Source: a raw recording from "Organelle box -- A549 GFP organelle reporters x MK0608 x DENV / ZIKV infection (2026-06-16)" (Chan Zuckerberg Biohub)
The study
Live human lung adenocarcinoma cells (A549), carrying a GFP organelle marker and an mCherry virus reporter, are filmed with or without dengue or Zika virus, and with MK-0608, an inhibitor of viral genome replication, or its solvent DMSO.

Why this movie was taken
It is one of 16 fields of the dengue plus 30 uM MK-0608 condition; the other conditions with this marker are uninfected with DMSO, uninfected with drug, and dengue with DMSO. Nobody chose it for what it shows. Top left: GFP-SEC61B (endoplasmic reticulum), maximum projection that may not span the whole cell depth. Top right: label-free phase, one plane. Bottom left: mCherry pAL40, a dengue infection sensor; from general knowledge, such sensors are anchored in the endoplasmic reticulum and enter the nucleus once cut by the viral protease. Bottom right: merge, GFP green, mCherry magenta. Four frames, at 0, 6, 12 and 18 h after the first; filming began a few hours after virus was added, dose not given. 0.353 µm per pixel. Gamma 0.7, fixed contrast, bright parts can saturate; no bleaching, drift or focus correction. Cells can move, divide or detach unseen between frames.

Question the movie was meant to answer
With virus and MK-0608 both present, where is the sensor signal in the cells over 18 h, and do the endoplasmic reticulum or the cells change?

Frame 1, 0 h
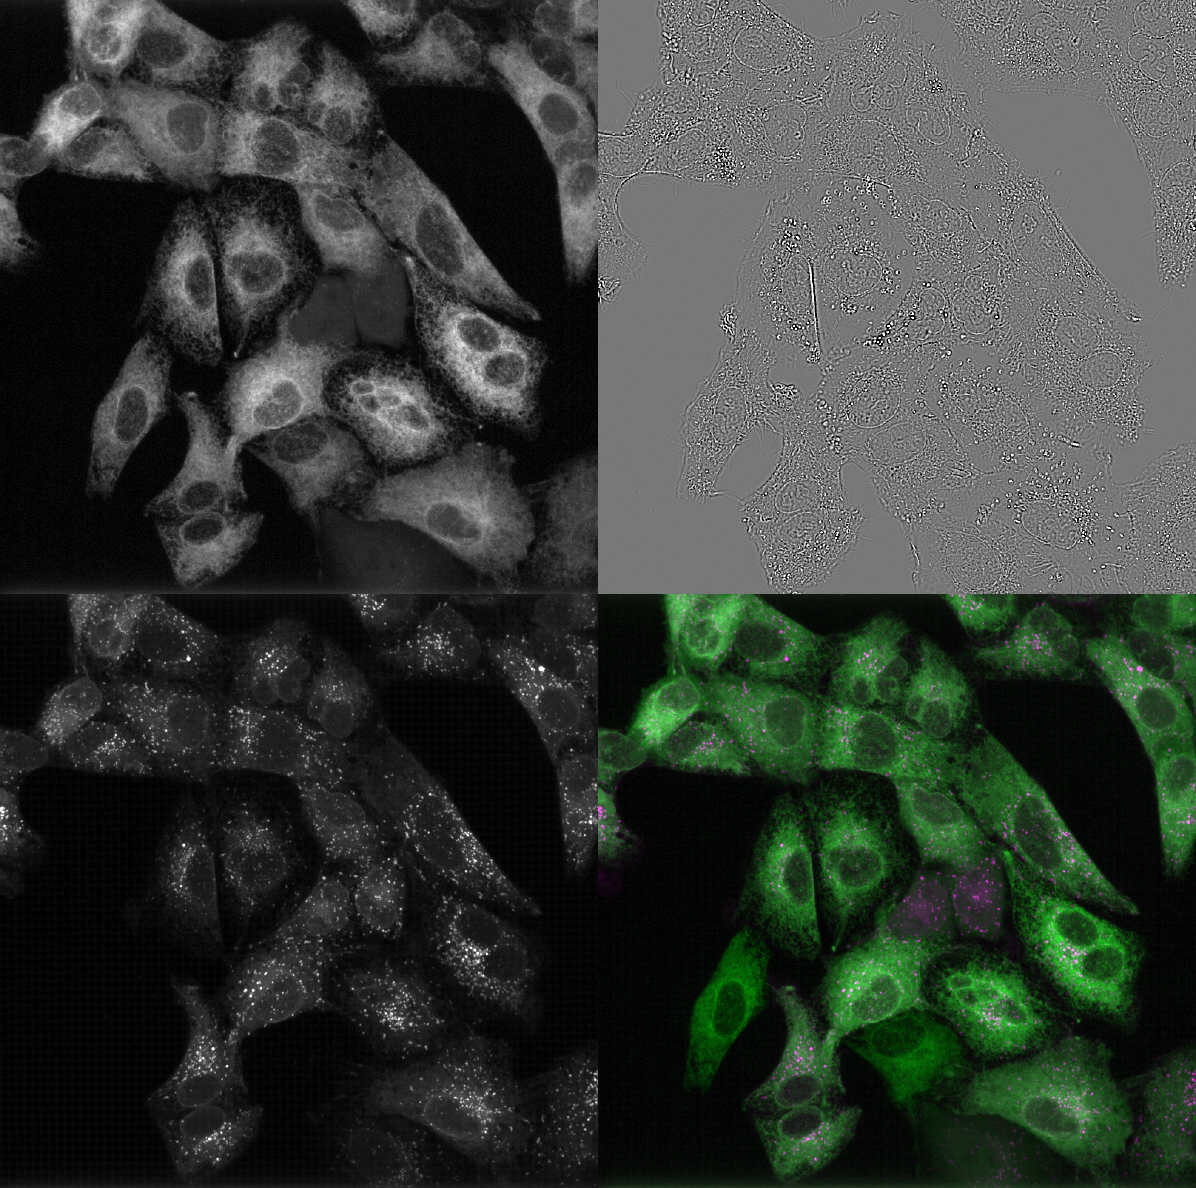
These A549 lung carcinoma cells carry the organelle that dengue depends on. SEC61B belongs to the translocon, through which new proteins enter the endoplasmic reticulum (ER). In other work, dengue's RNA is translated there into a polyprotein, the NS2B-NS3 protease helps cut it, and the polymerase NS5 copies the genome in pockets of ER membrane. MK-0608, a nucleoside analogue, should stop that copying but not entry or the first round of translation. The sensor tests whether enough protease accumulates to release mCherry into nuclei.

At this first time point the cells show little sign of protease activity. In most, the sensor lies in a faint cytoplasmic and nuclear-rim pool plus bright puncta, many clustered beside the nucleus, while nuclei stay equal to or dimmer than the cytoplasm. The puncta are probably lysosomes or aggregates holding acid-resistant mCherry. SEC61B outlines nuclear envelopes and a lacy peripheral network, denser near the nucleus, and the cells are spread and attached. Several have lobed or multiple nuclei. Reporter expression varies: two central neighbours have sensor but little SEC61B, and two others have SEC61B but almost no sensor, so they cannot report infection. Few hours have passed since virus addition, so quiet nuclei cannot yet separate drug action from early infection or uninfected cells.

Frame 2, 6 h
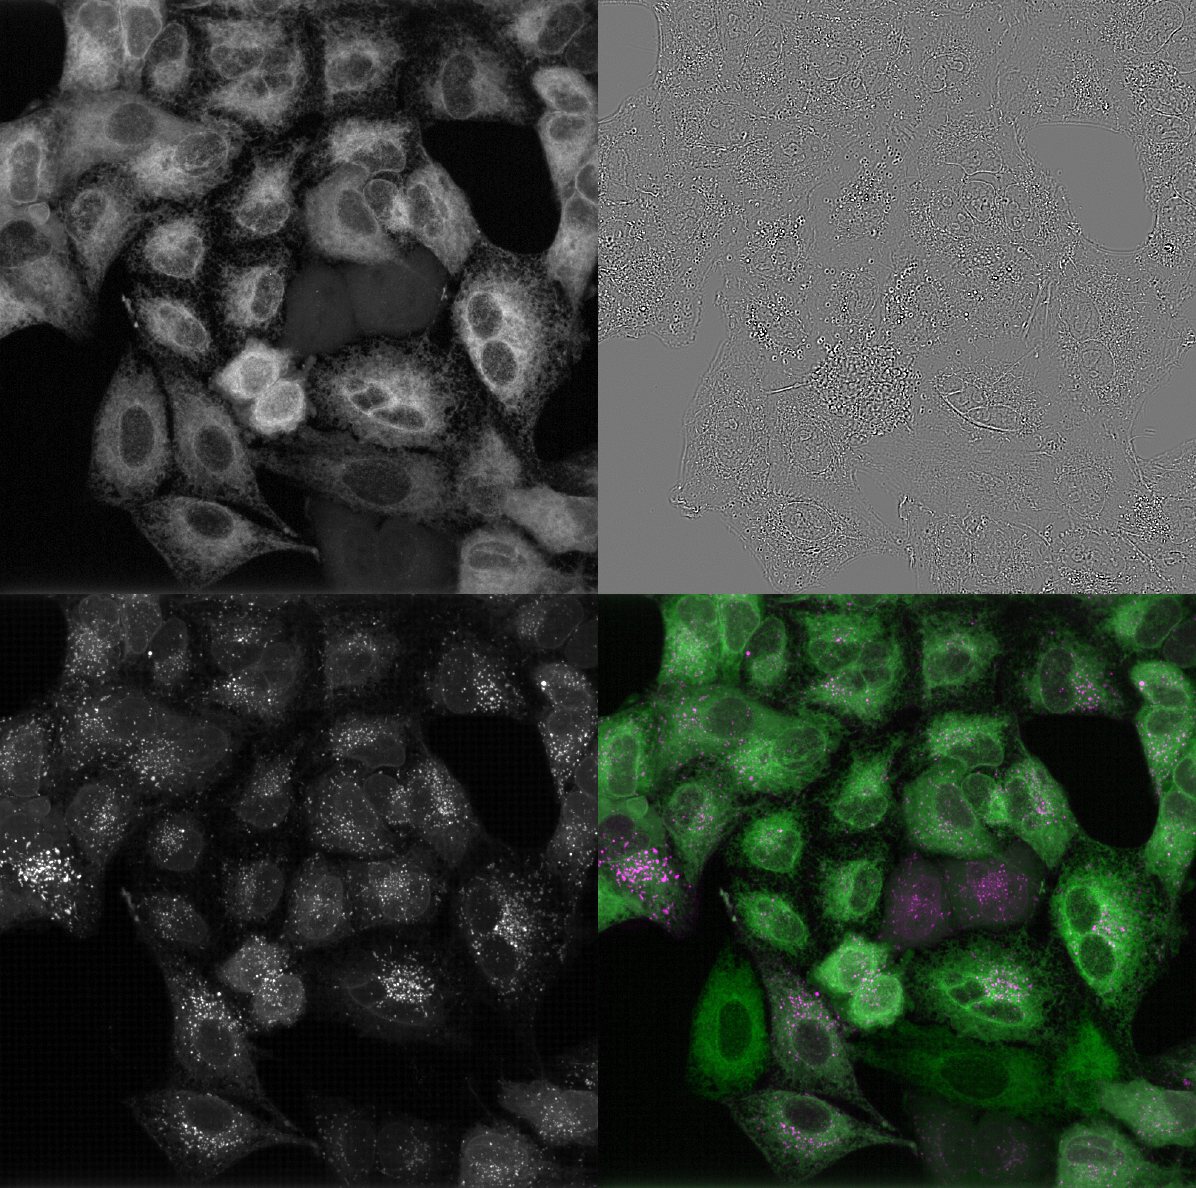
The cells are still growing and moving, and the sensor gives no clear sign of widespread protease activity. Two large neighbours left of centre appear to have divided unseen: four smaller cells with matching lacy SEC61B networks now occupy their area. Below them, a compact, rounded pair is probably newly divided daughters of the spread cell that was there before. Their brighter SEC61B and sensor, including over the nuclei, can be explained by thicker cells seen in projection, so this is weak evidence for cleavage. Other cells have moved in and partly filled the gaps.

Most other nuclei remain equal to or dimmer than the cytoplasm around them. In the four small cells they exceed the thin outer cytoplasm slightly, which may only be thickness. Sensor puncta gather more tightly beside the nuclei in the multilobed and binucleate cells, probably as lysosomes carried inward along microtubules, and one cell at the left edge holds especially large ones. SEC61B still forms reticular networks and intact nuclear rims. In two dengue fields with DMSO, many nuclei have already begun to fill by this time, so the quiet here is not only early timing. It fits MK-0608 limiting viral protein accumulation, though infection could also differ between wells.

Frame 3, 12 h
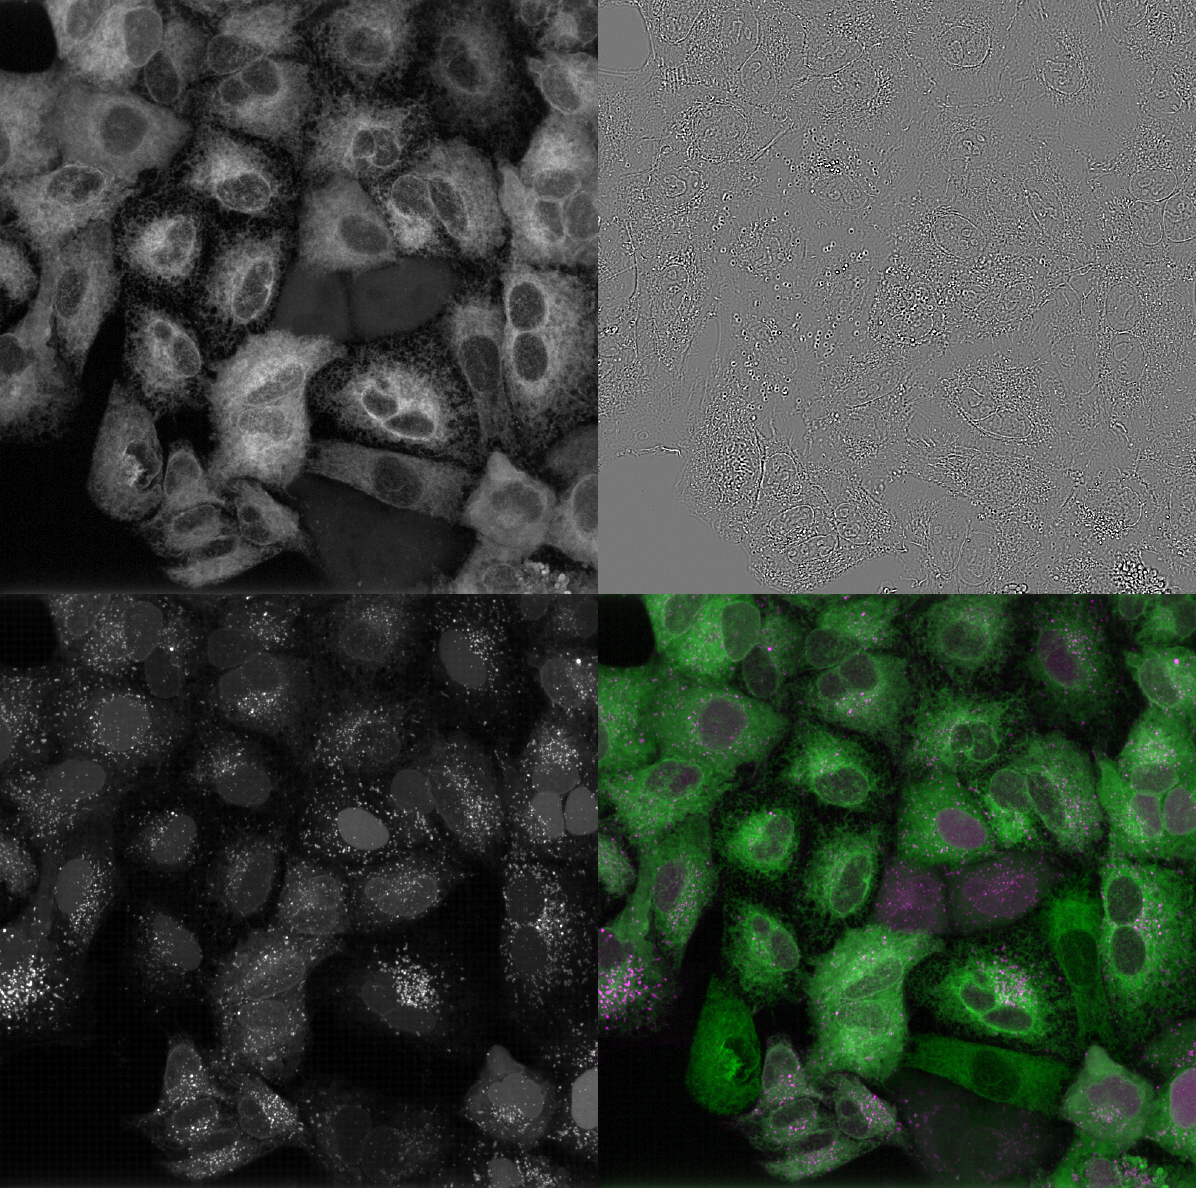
The sensor now reports viral protease activity in a subset of cells despite MK-0608. In the cell above the SEC61B-poor central pair, the nucleus has gone from level with its cytoplasm to about four times brighter, and a nucleus at the lower right edge is brighter still. Nuclei in the upper left, upper right and elsewhere along the right edge show weaker gains, as do the four small cells and, faintly, the multilobed cell beside the dense puncta. The clearest cells are spread, so thickness does not explain them. Uninfected fields, with or without the drug, show no such filling, so background cleavage is unlikely. Protease could have built up from translation of incoming genomes, or from replication that escaped the drug. The response lags: in dengue fields with DMSO most nuclei are already bright at this time.

SEC61B still forms networks and intact rims in nuclear-positive cells, whereas many dengue cells with DMSO now have a dense ER mass beside the nucleus. One lower-left cell has folded, bright ER indenting its nucleus, but it lacks sensor; it may be entering mitosis. The rounded pair has flattened and lost its nuclear excess, supporting newborn daughters and thickness. Sensor-positive cells below have probably divided too, from two to four.

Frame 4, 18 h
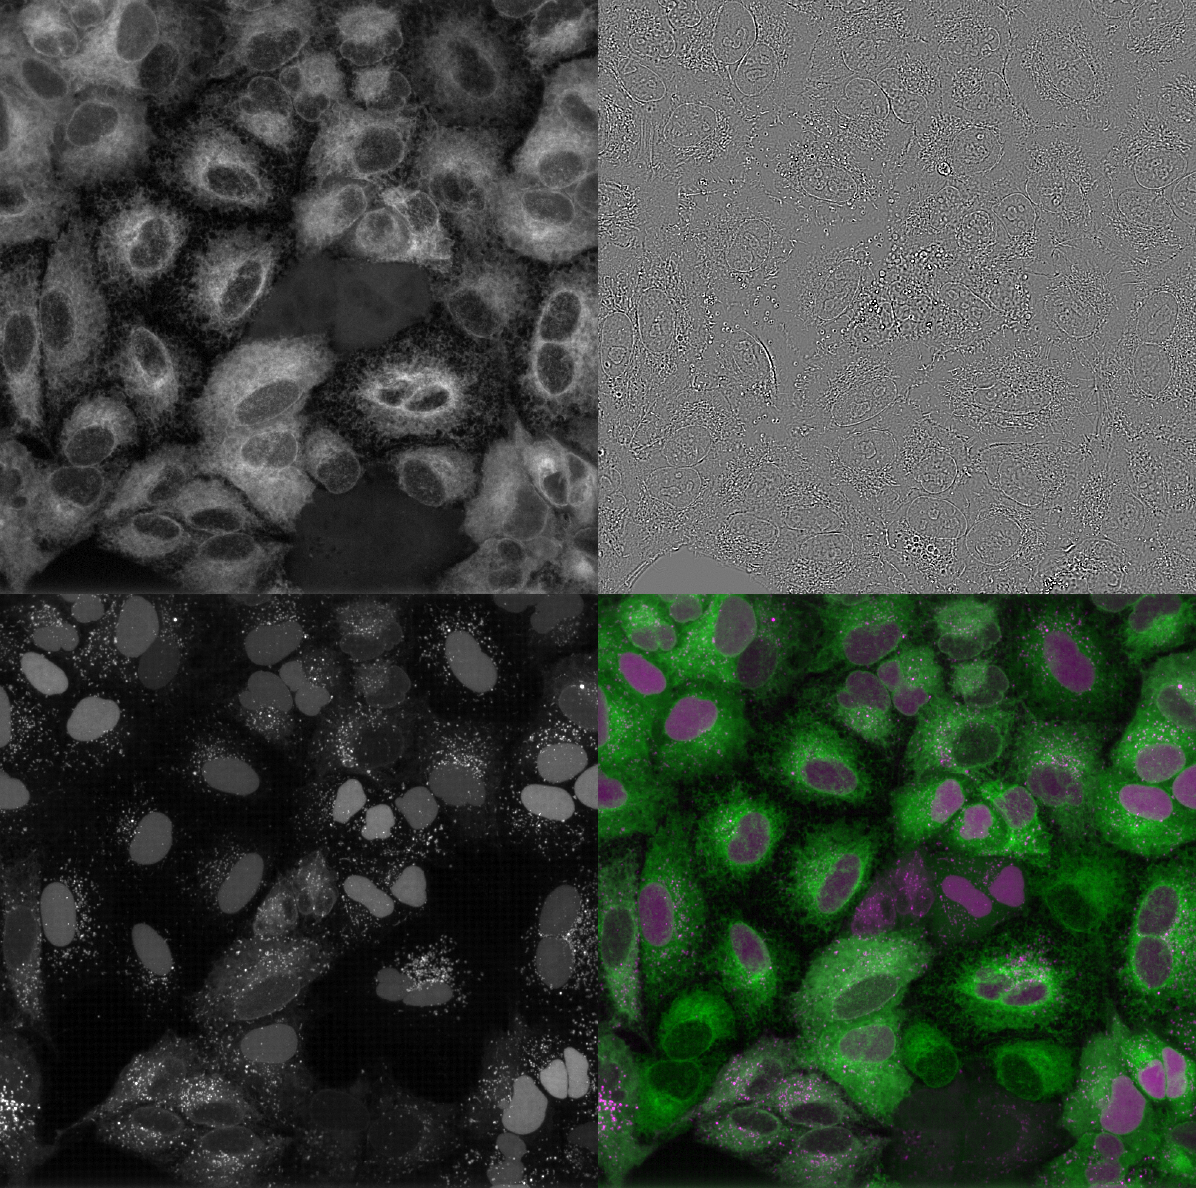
Cleavage of the sensor has spread to most sensor-expressing cells despite MK-0608: about seven in ten of 40 nuclei scored are now brighter than the cytoplasm, whose diffuse pool is largely depleted, as expected if released mCherry is imported. The multilobed cell with dense puncta has converted. Both SEC61B-poor central cells have probably divided unseen: the two nuclei on one side are bright, while the two on the other side keep sensor in the cytoplasm. Puncta persist, probably as lysosomal mCherry outside this pool. A lower-left cluster of four and a few others also keep dark nuclei, so conversion is not simply a product of time.

Uninfected fields remain unconverted, so this is a response to the virus. MK-0608 has delayed it rather than abolished it, since dengue fields with DMSO reached this stage by 12 h and have brighter nuclei now. Cleavage is cumulative, so modest protease from incoming genomes or incomplete block of replication could each suffice.

The ER keeps its networks and nuclear rims in nearly all cells, without the dense perinuclear masses seen widely in dengue with DMSO; only two compact lower-right cells show a local bright patch, which may be thickness. The sensor-negative cell with folded ER has probably divided, as has another, leaving smooth-nucleated pairs, so that fold was probably not lasting damage.

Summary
Dengue RNA is translated at the endoplasmic reticulum (ER), where the viral protease would cut the sensor and free mCherry to enter nuclei. MK-0608 should block genome copying but not entry, first translation or the protease itself. At 0 h the sensor lay in a faint cytoplasmic and nuclear-rim pool plus puncta, and most nuclei were no brighter than cytoplasm. At 6 h this largely held; a rounded pair, probably new daughters, looked bright because of thickness. By 12 h one spread cell above the SEC61B-poor pair and one at the lower right edge had clearly bright nuclei, and many others showed weak gains. By 18 h about seven in ten scored nuclei were bright and the diffuse cytoplasmic pool was depleted, while a lower-left cluster and a few others stayed unconverted. Most conversion therefore became visible between 12 and 18 h. Throughout, SEC61B kept its networks and nuclear rims, and cells filled the gaps by migration and probable division.

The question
The movie answers location clearly: the sensor is mainly cytoplasmic and punctate at 0 and 6 h, clearly nuclear in a subset at 12 h, and nuclear in most sensor-expressing cells at 18 h, with puncta persisting. The ER shows no lasting gross change, and the cells no widespread rounding or loss; unseen detachment remains possible. Comparison fields show what the drug does. Uninfected fields, with DMSO or drug, do not convert. In two dengue fields with DMSO, nuclei begin to fill by 6 h, most are bright by 12 h, and dense ER masses form beside nuclei by 12 to 18 h, like the perinuclear replication compartments described for flaviviruses (PMC10754076). Here and in a second drug-treated field, conversion lags by roughly 6 h and those masses are essentially absent. MK-0608 therefore appears to delay protease build-up and to prevent or delay ER remodelling, without stopping infection from being sensed. The fields come from one well per condition, so well differences in infection remain possible. The movie cannot separate translation of incoming genomes from residual replication; reported half-maximal doses against several flaviviruses, dengue included, are 5 to 15 µM (PMC4862633), so incomplete block at 30 µM is plausible.

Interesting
First, sensing and ER remodelling come apart. Some nuclei here at 18 h are as bright as those of DMSO cells with ER masses, yet their ER stays reticular. The sensor may integrate small amounts of protease, while ER clustering needs more viral protein. Confidence is moderate; staining NS3 and double-stranded RNA in the same cells would test it.

Second, conversion may follow family. The lower-left cluster, probably descended from two cells, stays dark, and the probable daughters of the two SEC61B-poor cells convert on one side only, yet the daughters of the rounded pair differ. Where one bright nucleus lay at 12 h, several lie at 18 h, so converted cells may still divide. Confidence is low; film every 10 minutes with a DNA marker.

Third, puncta persist after the diffuse pool is depleted, and they also occur in uninfected cells. They are probably lysosomal, since red fluorescent protein resists lysosomal breakdown (PMC9385206) and would be beyond the reach of protease and nuclear import. Test with LAMP1 co-labelling.

